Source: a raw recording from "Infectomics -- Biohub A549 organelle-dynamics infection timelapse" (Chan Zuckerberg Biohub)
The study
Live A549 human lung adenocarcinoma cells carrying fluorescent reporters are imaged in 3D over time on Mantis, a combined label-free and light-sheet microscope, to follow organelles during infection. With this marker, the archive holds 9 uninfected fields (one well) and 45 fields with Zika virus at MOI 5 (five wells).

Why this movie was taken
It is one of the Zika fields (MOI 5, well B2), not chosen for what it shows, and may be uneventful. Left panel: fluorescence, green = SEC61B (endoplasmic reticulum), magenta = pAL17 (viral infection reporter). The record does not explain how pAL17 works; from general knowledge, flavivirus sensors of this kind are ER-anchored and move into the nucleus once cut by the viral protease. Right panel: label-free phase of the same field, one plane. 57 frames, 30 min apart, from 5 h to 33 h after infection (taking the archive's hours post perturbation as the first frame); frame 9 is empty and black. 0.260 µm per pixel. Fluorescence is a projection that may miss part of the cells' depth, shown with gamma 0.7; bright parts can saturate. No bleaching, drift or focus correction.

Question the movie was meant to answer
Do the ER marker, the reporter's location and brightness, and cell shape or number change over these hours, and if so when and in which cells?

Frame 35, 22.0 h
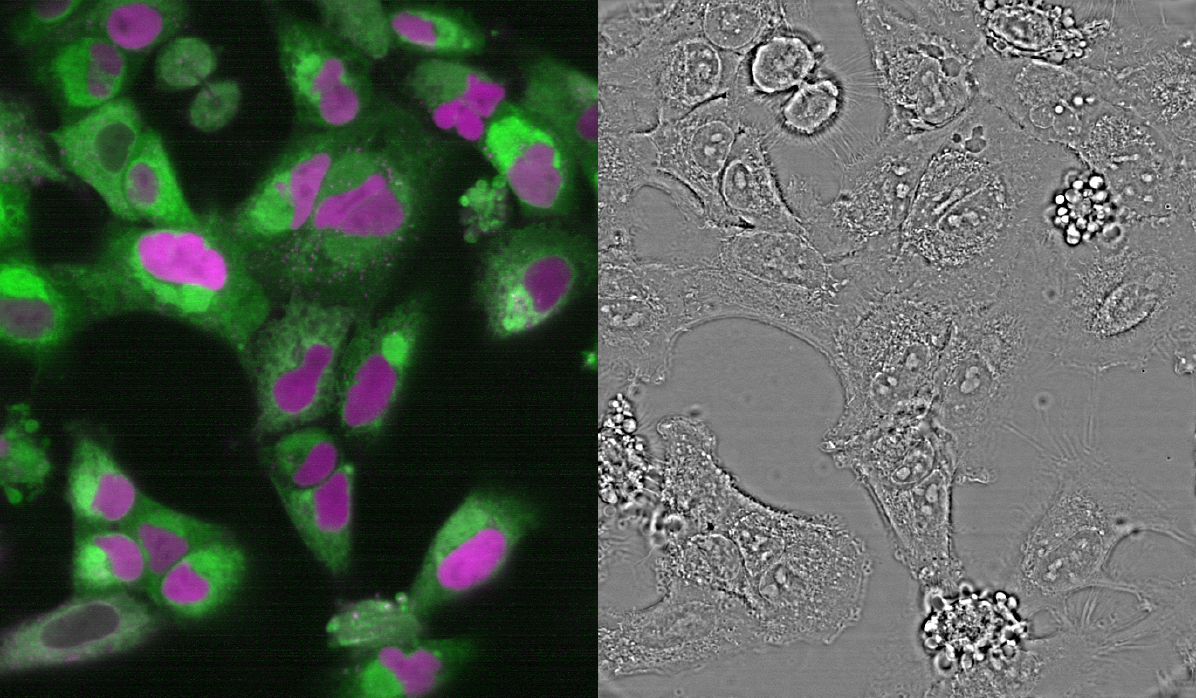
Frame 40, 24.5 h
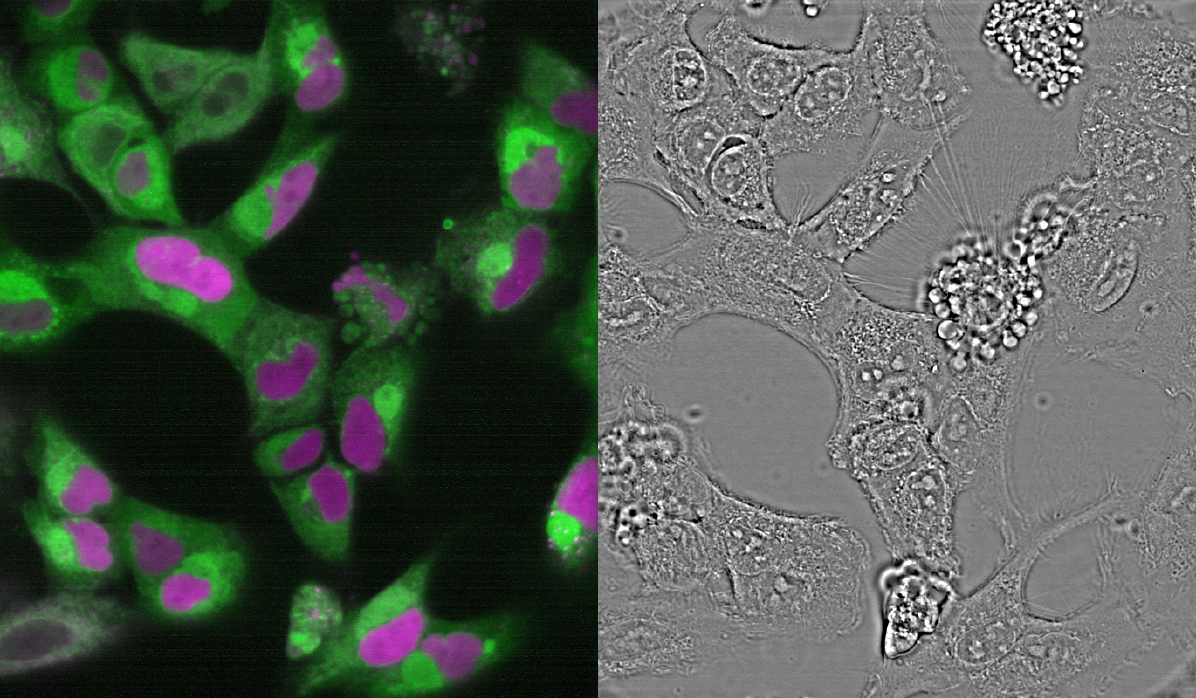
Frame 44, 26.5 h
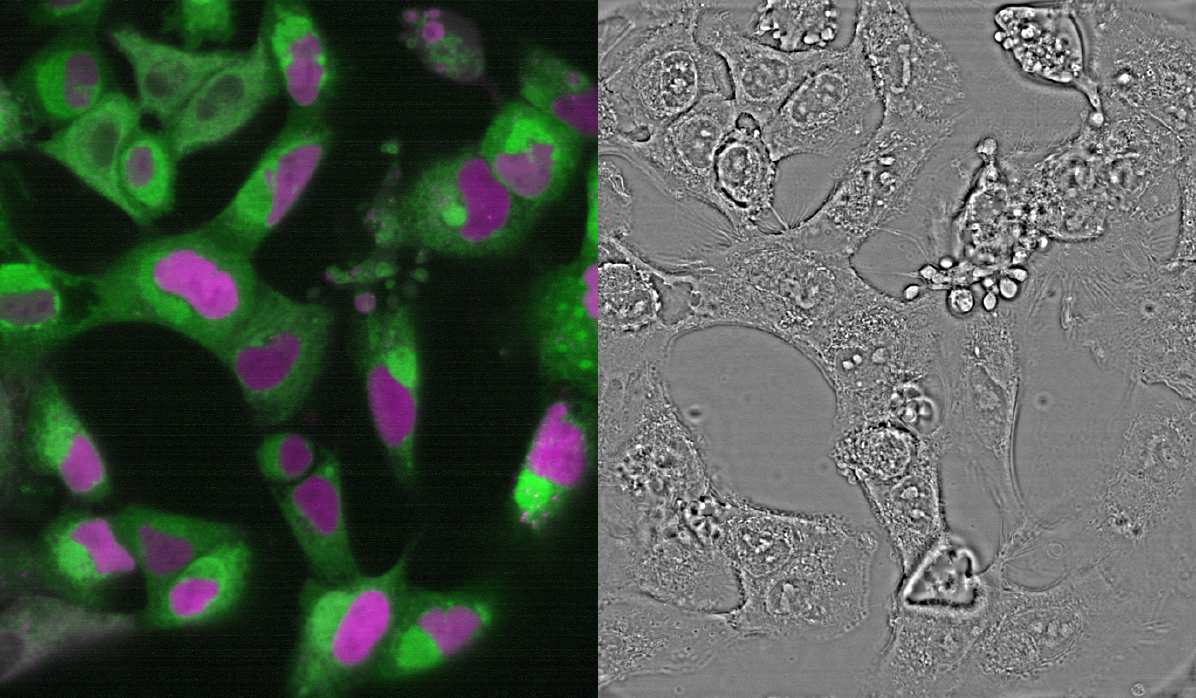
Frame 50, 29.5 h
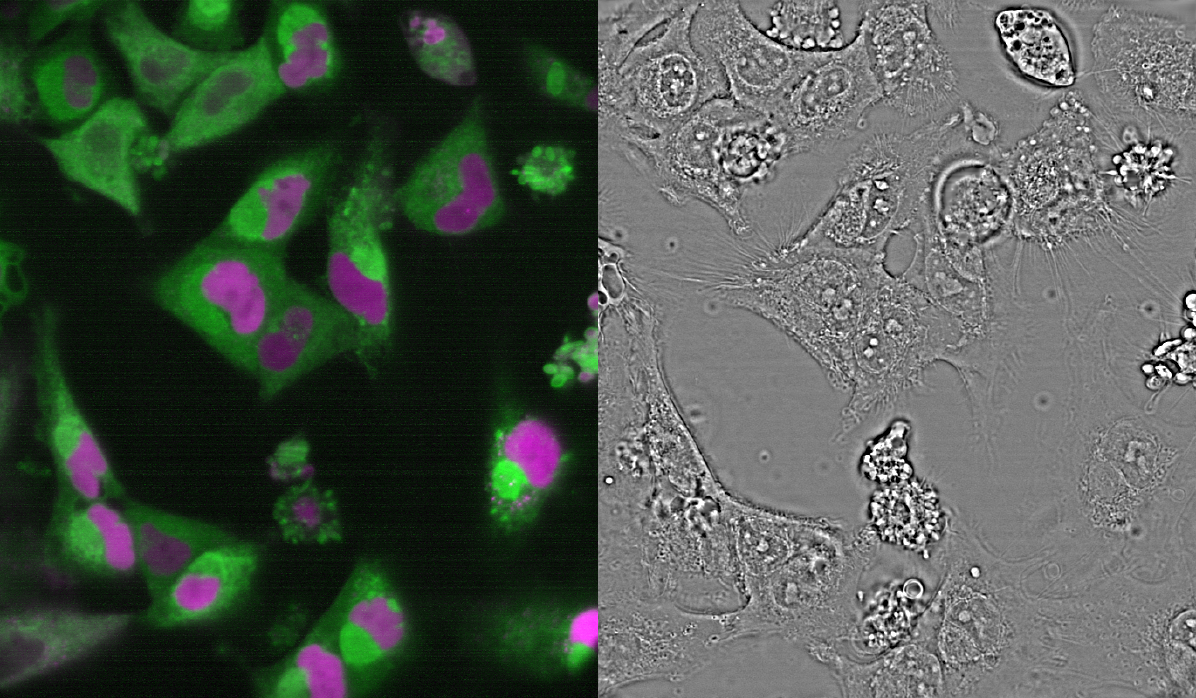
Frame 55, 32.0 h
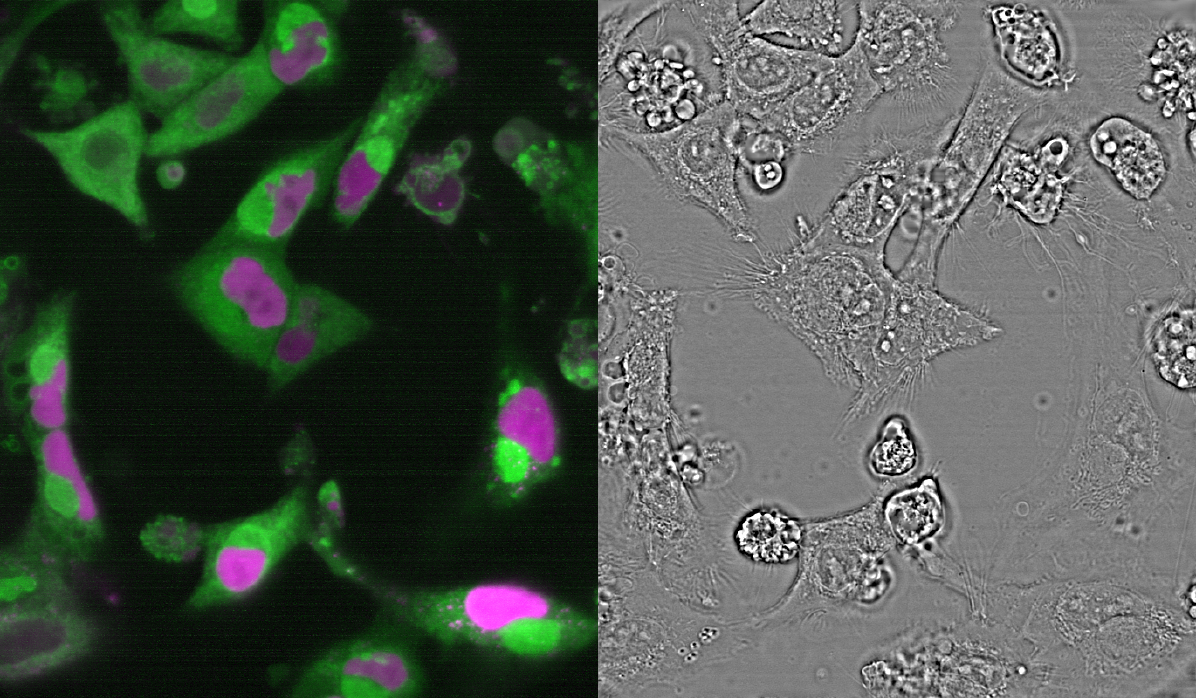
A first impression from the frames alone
A compact ER ball forms and dissolves, but the nucleus stays bent. Seen: this cell gathers patchy SEC61B into a rounded body by 24.5-25.5 h, which becomes smaller from 26.5 to 28.0 h and is diffuse by 29.5 h. The nucleus curves around it and is still strongly bent at 29.5-30.5 h, when no compact ball remains; the cell then dies at 31.0 h. Inference: the ER mass can be reversible, and nuclear bending does not need its continued pressure. The bend may be set by the cytoskeleton, a centrosomal structure or a viral core poor in SEC61B, with ER only filling the hollow, or the nucleus may relax slowly. This differs from a simple picture of steadily growing replication membranes pushing on the nucleus.

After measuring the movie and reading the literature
ER ball fades while the nucleus stays bent
In one cell of a Zika-infected lung cancer culture, a bright ball of endoplasmic reticulum beside the nucleus faded from view over about four hours, yet the nucleus was still bent in the last three frames before the cell collapsed.

Three decisive tests are missing and cannot be run on these files: the 3D volume, viral stains, and markers of the centrosome, cytoskeleton or lamina. What follows is one clear cell.

Cells infected with Zika virus gather endoplasmic reticulum into a dense body beside the nucleus, and the nucleus bends round it; a published study shows this, with the centrosome at the core. Similar bodies are common in the infected fields opened here.

In the flagged cell, patchy SEC61B rounds into a ball of about 70 square micrometres at 24-25.5 h, shrinks to 34 by 26.5 h and 24 by 28.5 h, and is undetectable at 29.5 h. Field brightness and the nuclear reporter hardly change, so bleaching is a poor explanation. Movement out of the projected depth is not excluded. Nearby SEC61B falls 41 per cent in total, but the measured area shrinks too and the mean falls only about 21 per cent, while the dimmest parts brighten: partly spreading, perhaps partly loss.

The nucleus does not straighten. Its concave area is 15-22 square micrometres round the full ball and 22-30 in the three ball-free frames before collapse at 31.0 h. The observation is right. A visible SEC61B ball is not needed to keep this nucleus bent for an hour.

Why is untested. The bend doubles just as the touching neighbour dies and the cell outline changes, so whole-cell reshaping may be enough. Slow nuclear recovery is weaker: the same nucleus lost a shallower bend within half an hour at 22.5-23 h, which also shows that bend and ER patch were loosely linked earlier. Reporter-positive puncta remain in the hollow, compatible with a centrosome or Golgi core, but this is inference.

It is not a rule. Of five ball cells followed in this movie, one loses the ball clearly, one weakly, and three keep it; two of three that die do so with the ball intact. In four other infected movies there is no clear repeat; of three cells followed, two keep the ball and one dim cell is ambiguous. Bent nuclei also occur in the one uninfected field, and the small field-wide comparison does not separate the conditions cleanly.

A live-imaging paper infers an irreversible trend of ER centralization. This cell is a possible exception, pending a 3D check. I found no printed account of the mass going while the bend stays, but read only passages.

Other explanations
1. Whole-cell reshaping after neighbour death, plus contraction before death (about 40%; can combine with ball loss). For: concave area 16 to 32 um2 between frames 48 and 49 as the neighbour dies; new outline and retraction fibres. Against: a bend existed hours earlier.
2. Slow nuclear recovery (about 20%). For: ball-free time is only about 1 h and the bend is smaller at 52. Against: the same nucleus went from 13 to 2 um2 within 30 min at 36-37, and the bend deepens rather than relaxes.
3. Ball moves out of the projected depth (about 20%). For: projection may not span the cell; zone sum falls. Against: gradual over about nine frames, nucleus equally bright and sharp. Untested.
4. SEC61B leaves while viral membranes stay as a SEC61B-poor body (about 20%). For: mean zone signal falls about 21%. Against: no clear residual body in phase (one plane, weak test).
5. Ordinary A549 nuclear lobing (about 15%). For: in the control, 14-75% of segmented nuclei have solidity below 0.92 (n 3-7 per frame), overlapping infected fields. Against: the curve fits the ball at 40-48.
6. Bleaching or display (<3%): adjacent cells' balls stay bright.

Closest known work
Nearest: PMC8699624 (opened, passages): Zika viroplasm is a toroidal perinuclear ER mass round the centrosome with Golgi and a microtubule cage; the nucleus is 'typically distorted into a concave bean-like shape' beside it. Same: ER mass plus bent nucleus. Left as new: one cell where the mass goes and the bend stays.
PMC10754076 (opened, passages): live imaging of Zika ER clusters merging into perinuclear compartments of 50-300 um2; most early clusters disappear as central ones form; division is hardly seen, implying an 'irreversible trend'. Same: formation and size. Different: here a central mass is lost.
PMC13288479 (opened, passages): Zika and West Nile in A549; asymmetric replication clusters at the MTOC in a vimentin cage, West Nile clusters still present by 60 h; HDAC6 knockdown prevents clustering and activates a death pathway. Same cell line. Different: no per-cell loss in the passages read.
PMC13517270 (opened, passages): NS3 alone makes a similar compartment.
PMC9640912 (opened, passages): similar ER-to-nucleus reporter, live dengue imaging; no matching loss in passages read.
PMC8730821 (abstract only): nuclei irreversibly shaped by viscous stresses; relevant to rival 2.
PMC7708840 (abstract only): dense central tubular ER in Zika infection.

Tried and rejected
First nuclear masks merged the target with its neighbour (frames 42, 43, 45-47); replaced by a green/red-ratio watershed and checked on overlays. Masks before frame 34 are rough. A ball mask excluding reporter-positive pixels wrongly deleted the early ball. Whole-cell sums merged touching cells. Peak values at 51-52 include debris, so the peak-ratio correlations (rho 0.60 and -0.64) are not used; successive frames of one cell are not independent either.
Second cell, main movie: peak SEC61B 0.70 to 0.38 and largest concavity about 4 to 10 um2 between 22 and 29 h. Weak: the ball mask still reads 72-89 um2 at 27-28.5 h, the median also falls, concavity returns to about 6 by 32-33 h, and an opposite-side notch is visible at 38-44, so the largest concavity is not always on the ball side. The solidity correlation (rho 0.83) is therefore not used as proof.
Dim A4 cell: concavity jumps 9, 1, 10 um2 in successive frames with little ball change, and tracking failed at 48-54; this shows how unsteady the measure is in dim nuclei.
Field comparison: control n 3-7 per frame, bent nuclei frequent, half of control nuclei exceed the ER ratio cut at frame 11; it does not establish an infection-specific bend.

